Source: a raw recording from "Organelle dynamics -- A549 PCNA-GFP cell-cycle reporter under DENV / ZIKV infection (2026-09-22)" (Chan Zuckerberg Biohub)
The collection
Live A549 human lung adenocarcinoma cells, endogenously tagged with PCNA-GFP, were filmed uninfected (well C2) or with Dengue (C3) or Zika virus (C4), both at MOI 5, 28 fields per condition, to follow a cell-cycle reporter and cell structure during infection. 70,000 cells were seeded per well; imaging was on the mantis label-free and light-sheet microscope.

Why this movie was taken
It is one of the Zika fields (well C4), not chosen for what it shows. Left: PCNA fluorescence (white), a reporter of S-phase DNA replication foci. Right: label-free phase of the same field, one plane. No channel reports which cells are infected. 91 frames, 30 min apart, from 3 h to 48 h after infection; virus was added before filming. 0.227 µm per pixel. Fluorescence is a projection that may not span the full cell depth, reduced in size, with gamma 0.55 and fixed contrast; the brightest parts can saturate. Bleaching, drift and focus are uncorrected. Fields of one well can overlap, so they are not independent replicates. Virtual-stain channels are not shown.

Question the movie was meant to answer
How do PCNA signal, nuclei, division and cell shape behave over time in a Zika-exposed culture, compared with uninfected and Dengue fields?

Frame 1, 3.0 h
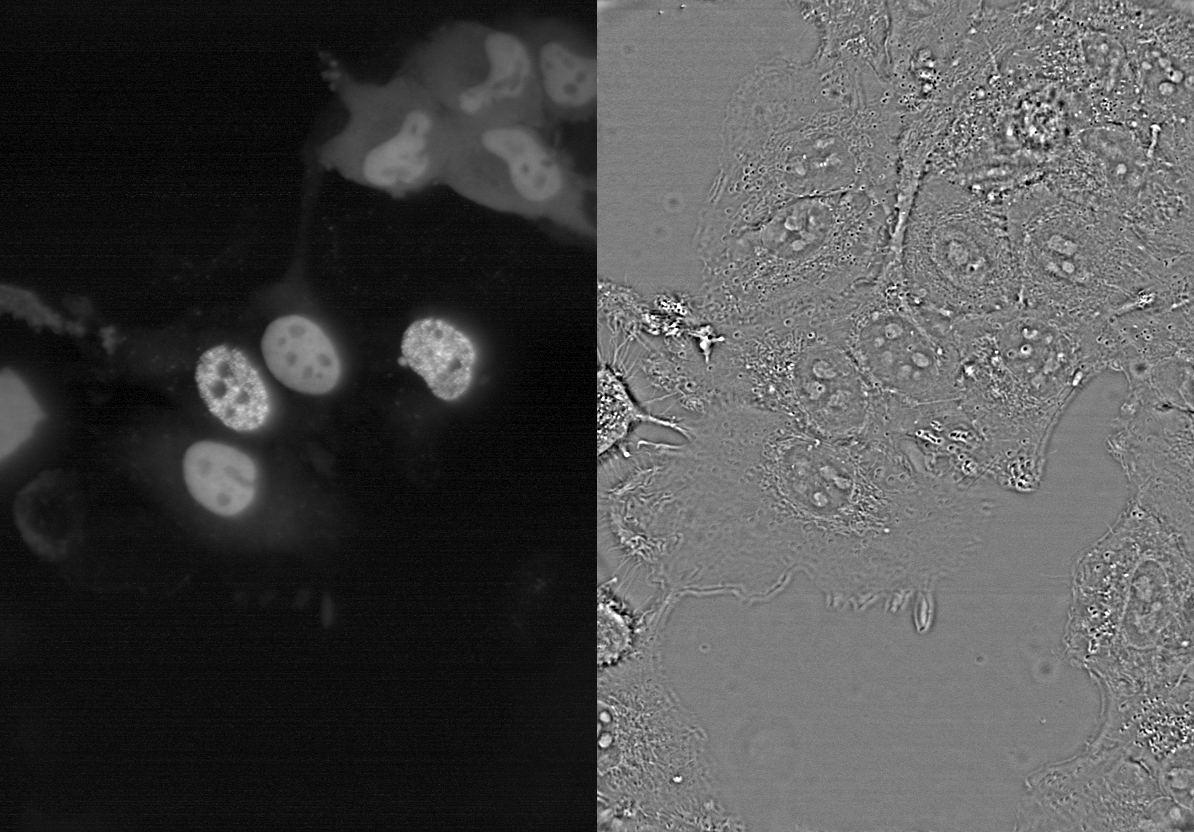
A549 cells are an epithelial lung cancer line that spreads, migrates and divides on the substrate. PCNA is the sliding clamp that holds DNA polymerases on their template. In S phase it gathers at replication sites as foci, while in G1 and G2 it is diffuse in the nucleoplasm and largely excluded from nucleoli. Zika is an RNA virus known to enter by endocytosis and replicate on remodelled ER membranes, so any effect on nuclei or division would be indirect. The movie asks whether cycling and cell shape change as infection could progress.

At 3 h the layer is only partly confluent, with spread cells bordering bare substrate. Two central nuclei are replicating DNA, with fine PCNA foci throughout the nucleoplasm, as in early to mid S phase. Two neighbours carry smooth PCNA around dark nucleoli, so they are in G1 or G2, which one frame cannot separate. Several intact nuclei visible in phase have almost no PCNA signal, so the reporter probably follows only some cells. A cluster at one corner has lobed nuclei and marked cytoplasmic signal, perhaps from different tag expression or cell thickness. A rounded cell at the edge keeps retraction fibres and could be mitotic or stressed. Nothing here can be assigned to Zika; this is the baseline.

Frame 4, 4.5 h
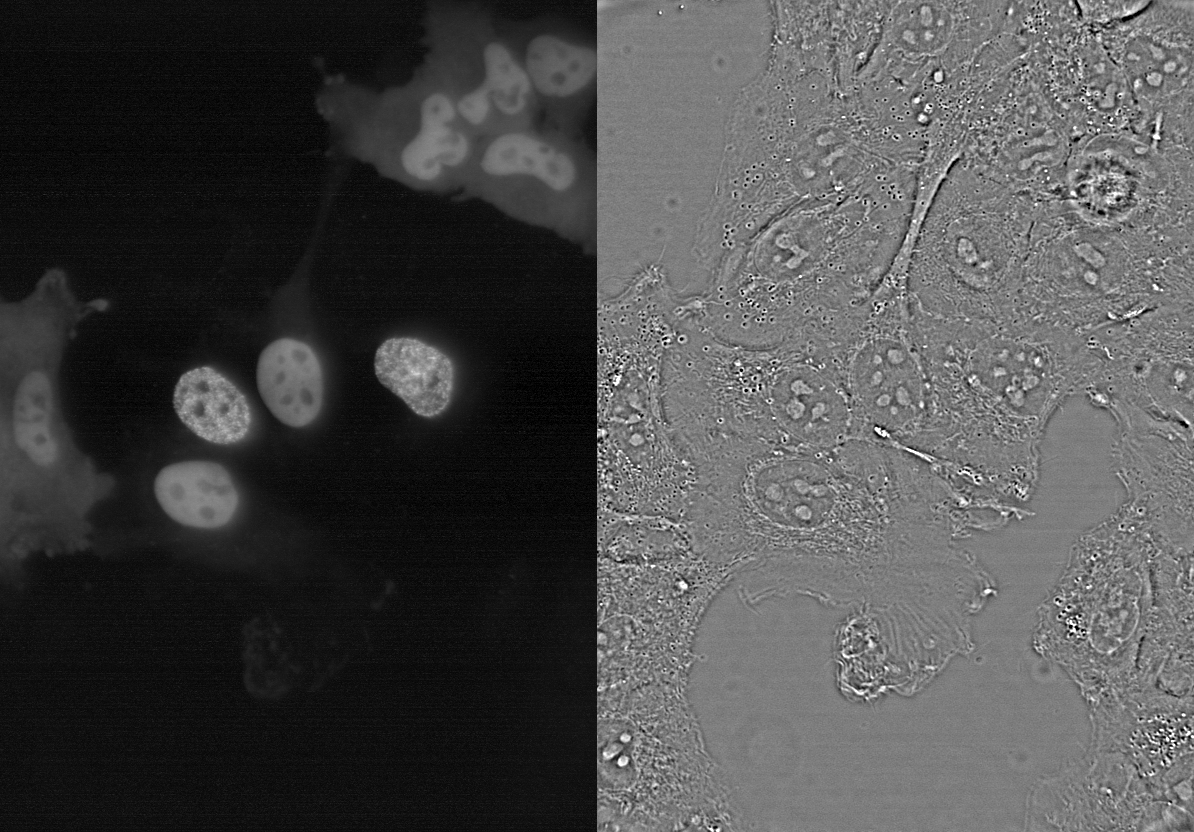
The cell that was rounded at the layer's edge has re-attached and spread. It was already flattening at 3.5 h, and by 4.0 h it shows an interphase nucleus with dark nucleoli and marked cytoplasmic PCNA, like the corner cluster. Its recovery argues against the rounding having been terminal stress. It could have been leaving mitosis, but with no chromosome separation or sister cell seen, simple re-adhesion fits too. Its lamella, with neighbouring cells, has covered the gap briefly open beside it, probably by actin-driven protrusion.

The two replicating nuclei keep their PCNA foci and the two smooth ones stay diffuse. No cell crosses a phase boundary, as expected when S phase lasts many hours. The corner cluster's lobed nuclei change shape as their cells move, so they are deformable.

A small ruffled body with a fan-like lamella has appeared over bare substrate since 4.0 h. It may be a settling cell or a protrusion from the central cell; no nucleus is clear. None of this points to Zika.

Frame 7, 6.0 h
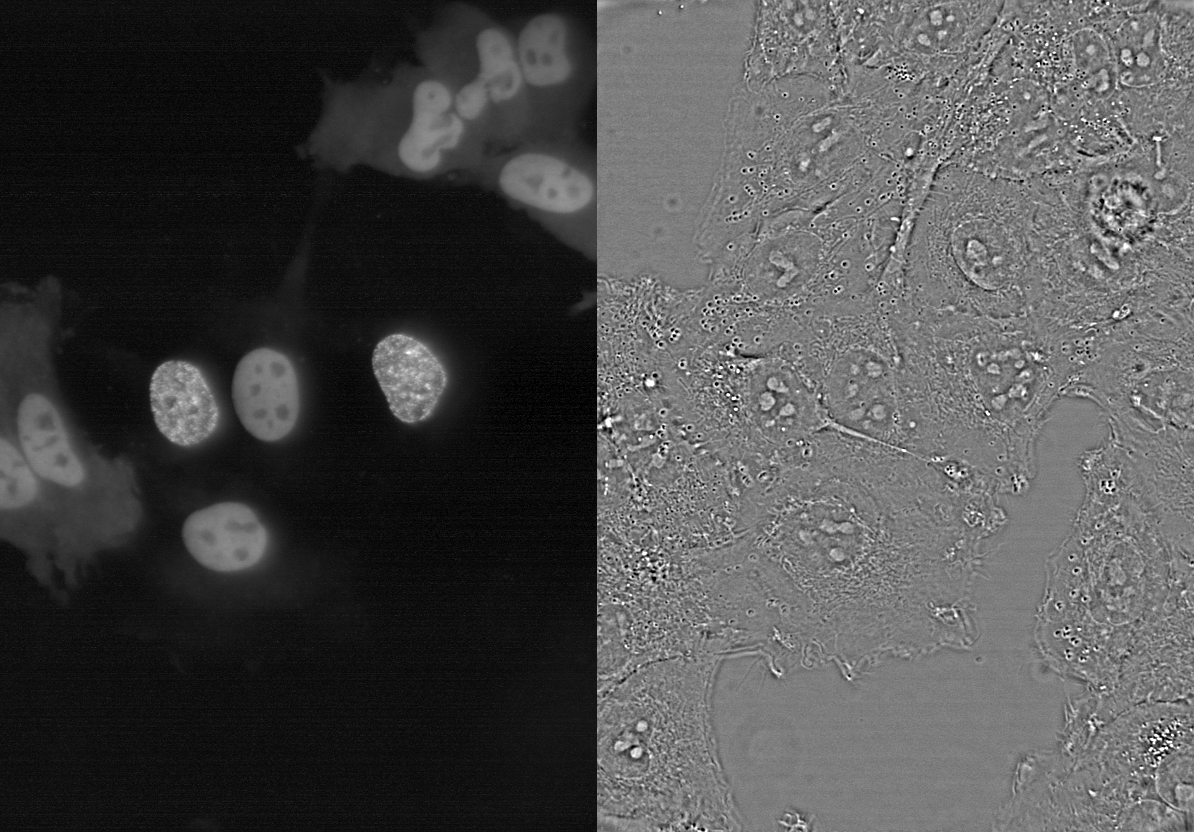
The lower central cell is migrating into the open gap, which corrects my last note: the ruffled body was most likely its own leading edge, not a settling cell. The ruffle widens into a band along the front by 5.0 h, then gives way to a broad, flat lamella. The nucleus takes its largest step forward between 5.0 and 5.5 h, after the front has spread. Actin-driven protrusion with adhesion and nuclear pulling would produce that order. The faint PCNA signal in the ruffle was probably thick, folded cytoplasm.

At the layer's edge, the re-attached cell's nucleus has broadened and stands out more from its cytoplasm, and a similar nucleus has moved into view beside it. They could be sisters re-importing PCNA after mitosis, two neighbours or one binucleate cell; any division happened unseen.

The two replicating nuclei stay in S phase; the one nearer the gap shows somewhat coarser PCNA clusters, perhaps progression, though focus could contribute. Nothing here separates Zika from normal behaviour.

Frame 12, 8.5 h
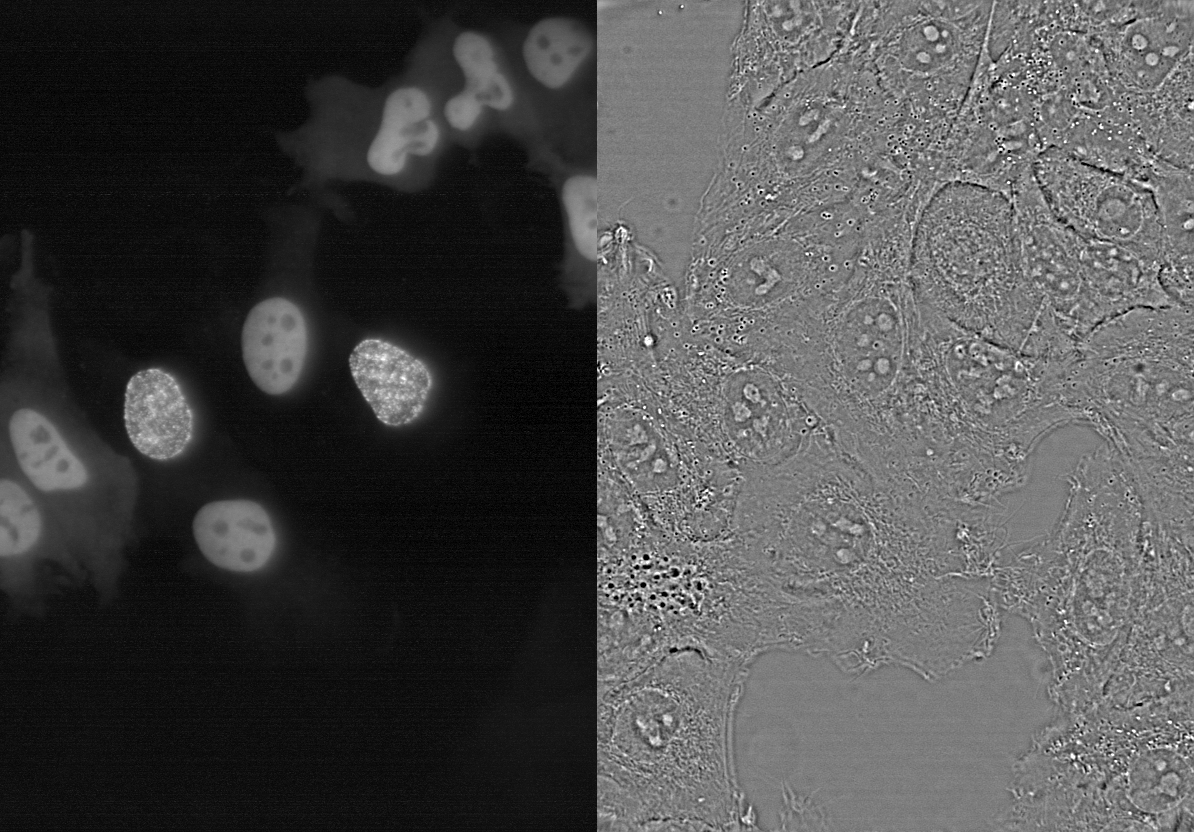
A cell without detectable PCNA signal completes division here, so the culture still supports mitosis 7 h after virus was added. It is flat beside the labelled corner group at 6.0 h, with bar-shaped nucleoli; by 6.5 h these have dissolved into a granular nucleus, as in prophase. At 7.0 h two adjoining rounded daughters stand in its place, and by 7.5 h both have flattened, with many small nucleoli re-forming. Rounding, division and re-spreading thus take about an hour, and they support the idea that the reporter misses some cells. The round, knobbly cell that has lain over this group since 3.0 h is a different one: it is last seen at 6.5 h, and a third, flatter cell with its own nucleus occupies that spot at 7.0 h, so it probably settled and spread. Next to them another unlabelled cell draws in its margin and its nucleoli fade by 8.5 h, so it is probably entering mitosis.

The two replicating nuclei remain in S phase; the one nearer the gap has clustered foci, some at the nuclear rim, suggesting progression toward mid S. The central cell's lamella now reaches the cell across the gap, dividing the bare space.

In a cell at the layer's left, a patch of dense round vesicles has become conspicuous. These could be lipid droplets, lamellar bodies or vacuoles, and focus may contribute; none of this identifies infection.

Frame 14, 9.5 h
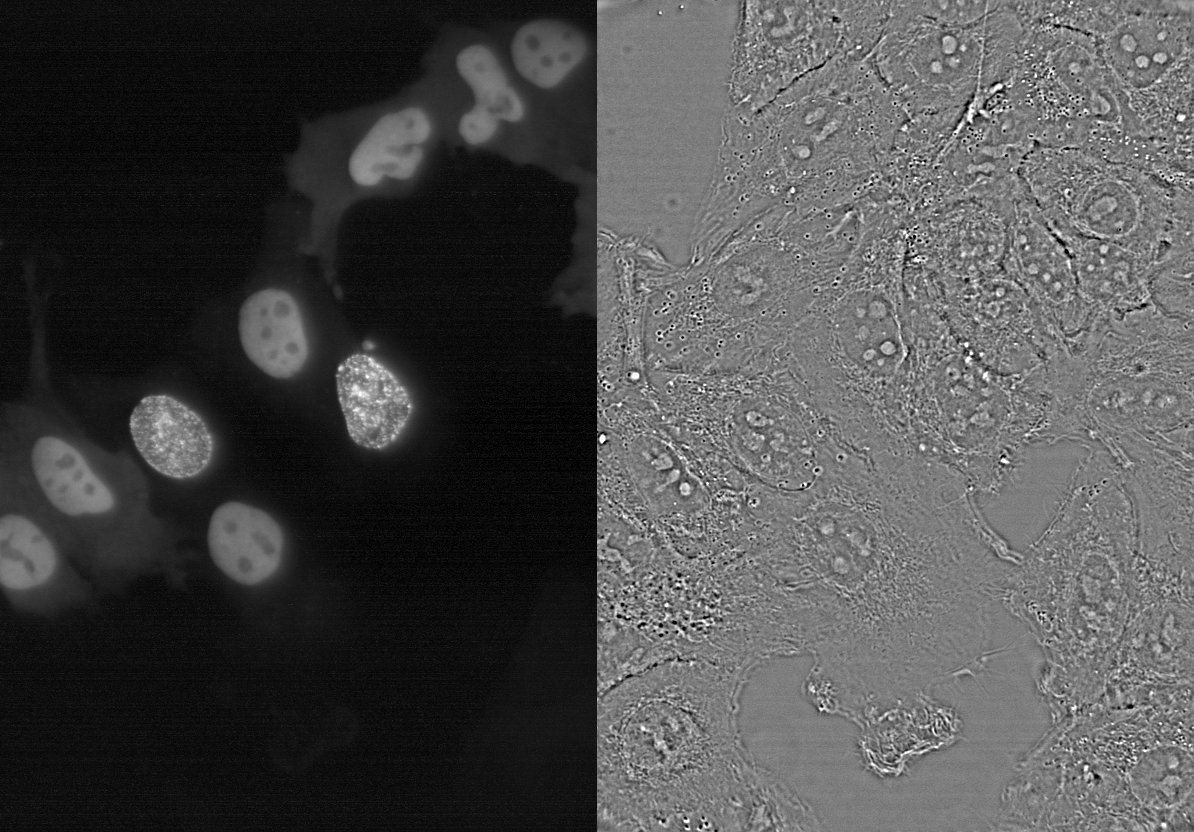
The cell that was rounding at 8.5 h has divided, confirming that it was entering mitosis. At 9.0 h two rounded, thick-edged daughters lie side by side, and by 9.5 h they have flattened among their neighbours, with compact nuclei and visible nucleoli. This second division of a cell without detectable PCNA signal shows that the spindle, cytokinesis and re-adhesion still work here, though neither daughter's infection status is known.

The two replicating nuclei remain in S phase. The one nearer the gap has more conspicuous clusters and rim foci, consistent with continued progress toward mid S. A small PCNA-positive body, a bump on its edge at 9.0 h, now sits just outside it, probably a micronucleus or nuclear bud emerging from overlap.

The central cell pushes a new ruffled lamella into the lower gap, mostly after 9.0 h, suggesting bursts of actin assembly. The vesicle patch at the layer's left is already less distinct, so its earlier prominence may have reflected focus or vesicle movement.

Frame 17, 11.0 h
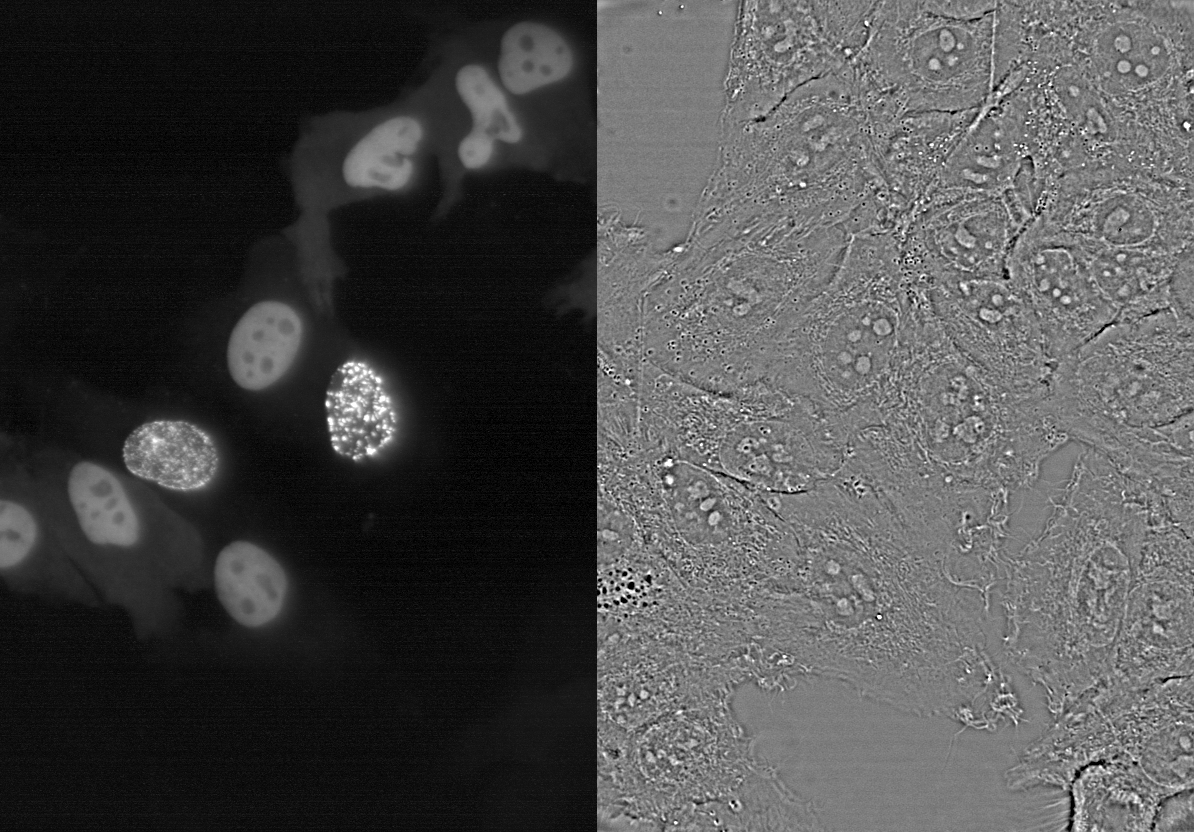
The replicating nucleus nearer the gap is moving deeper into S phase. Its PCNA has gathered into fewer, larger, discrete foci, with darker nucleoplasm between them and many foci at the rim. The change is gradual through 10.5 h and clearest at 11.0 h. In other mammalian cells, this pattern marks mid-to-late S, when clustered origins in peripheral and other heterochromatin fire. The second replicating nucleus still has fine foci but is gaining a rim, so it probably follows the same programme with a delay. The smooth nuclei remain in G1 or G2.

The small PCNA-positive body merges with the nuclear outline by 10.5 h, so overlap, rather than budding, could explain its coming and going.

The central cell's ruffle swings sideways and reaches the cell across the lower gap by about 10.5 h; the ruffle has shrunk by 11.0 h, as if contact damps protrusion. A thick-edged, rounded cell appears at the lower border at 11.0 h, possibly mitotic. The vesicle patch persists, contrary to the fading I suggested. No change identifies Zika.

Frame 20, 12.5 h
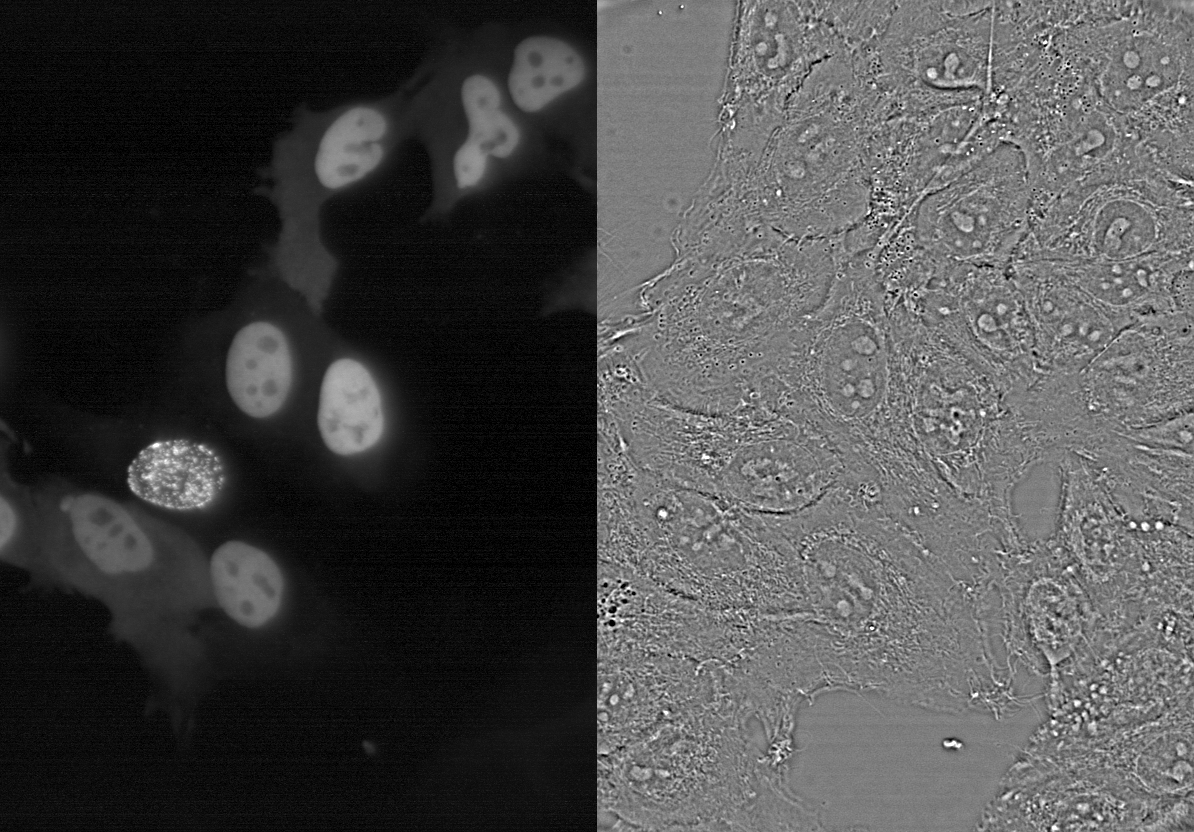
The replicating nucleus nearest the gap has finished S phase. Its many large PCNA foci at 11.0 h are reduced by 11.5 h to a few points in a smooth nucleoplasm with dark nucleoli, and almost none remain by 12.5 h. PCNA has probably been unloaded from finished DNA (in other cells by the ATAD5 complex), leaving a free nuclear pool. Because the order is known, this smooth nucleus can be called G2. Having held foci since 3 h, it replicated for at least 8 h, so Zika exposure did not prevent completion. The second nucleus develops coarser clusters and a stronger rim, following with a delay.

An unlabelled cell beside the gap divides quickly: it contracts at 11.5 h, forms two rounded daughters by 12.0 h, and these flatten by 12.5 h. The rounded cell at the lower border re-spreads by 11.5 h, but its division is unclear. A smooth nucleus below the second replicating one gains a small PCNA-positive bump, possibly a bleb or micronucleus.

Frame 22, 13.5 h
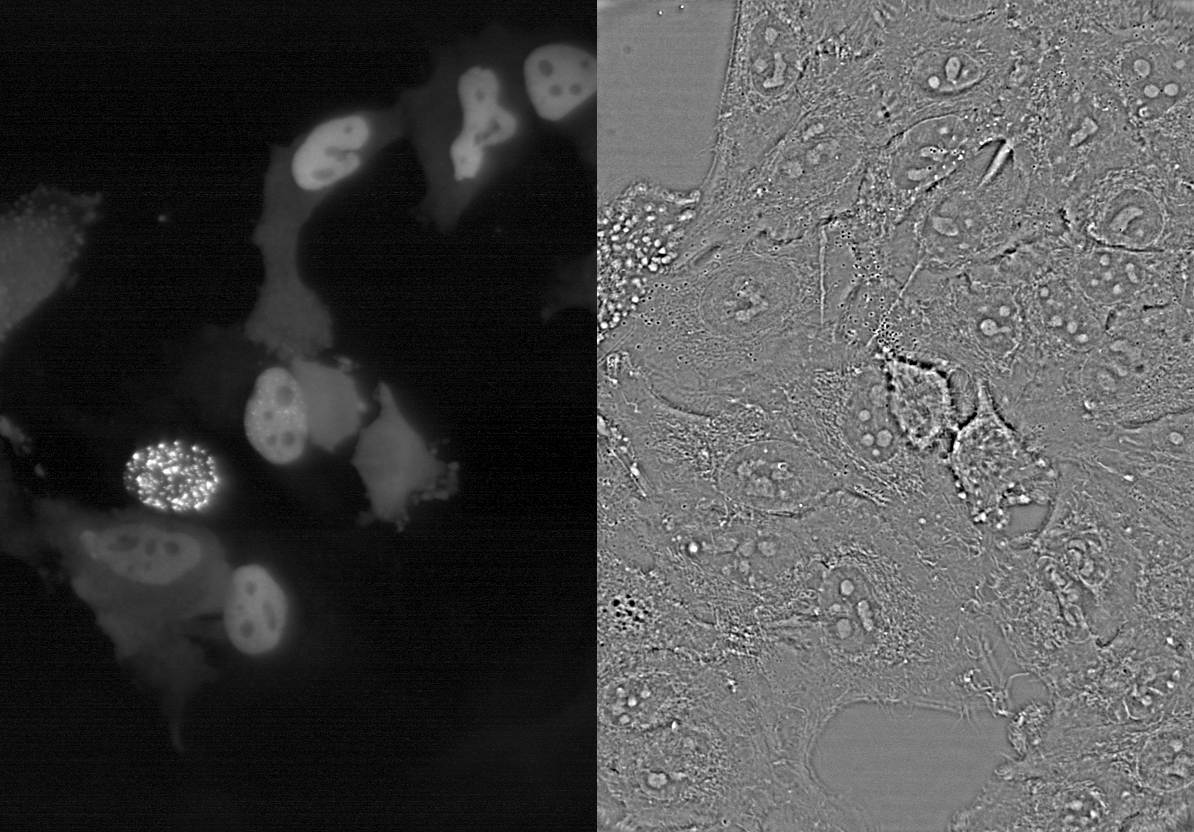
A PCNA-tagged cell completes mitosis here, showing that its smooth nucleus was in G2 at 12.5 h. By 13.0 h the cell has rounded, its nuclear envelope has opened and PCNA has spread through the whole cell, excluded only from a dark central bar, the metaphase plate. By 13.5 h two daughters have separated. Both are still thick, with PCNA diffuse and no distinct nuclei, so re-import has yet to become visible.

Its neighbour, smooth at 12.5 h, has gained fine PCNA points by 13.5 h. Clamps are probably loading at the first origins, a G1-to-S transition, but the foci must multiply to confirm it. The remaining replicating nucleus now has large, discrete foci over darker nucleoplasm, so it is following the other into mid-to-late S.

A cell packed with vesicles or surface blebs enters along the layer's edge, with PCNA signal in its cytoplasm. It may be migrating or stressed; infection cannot be inferred.

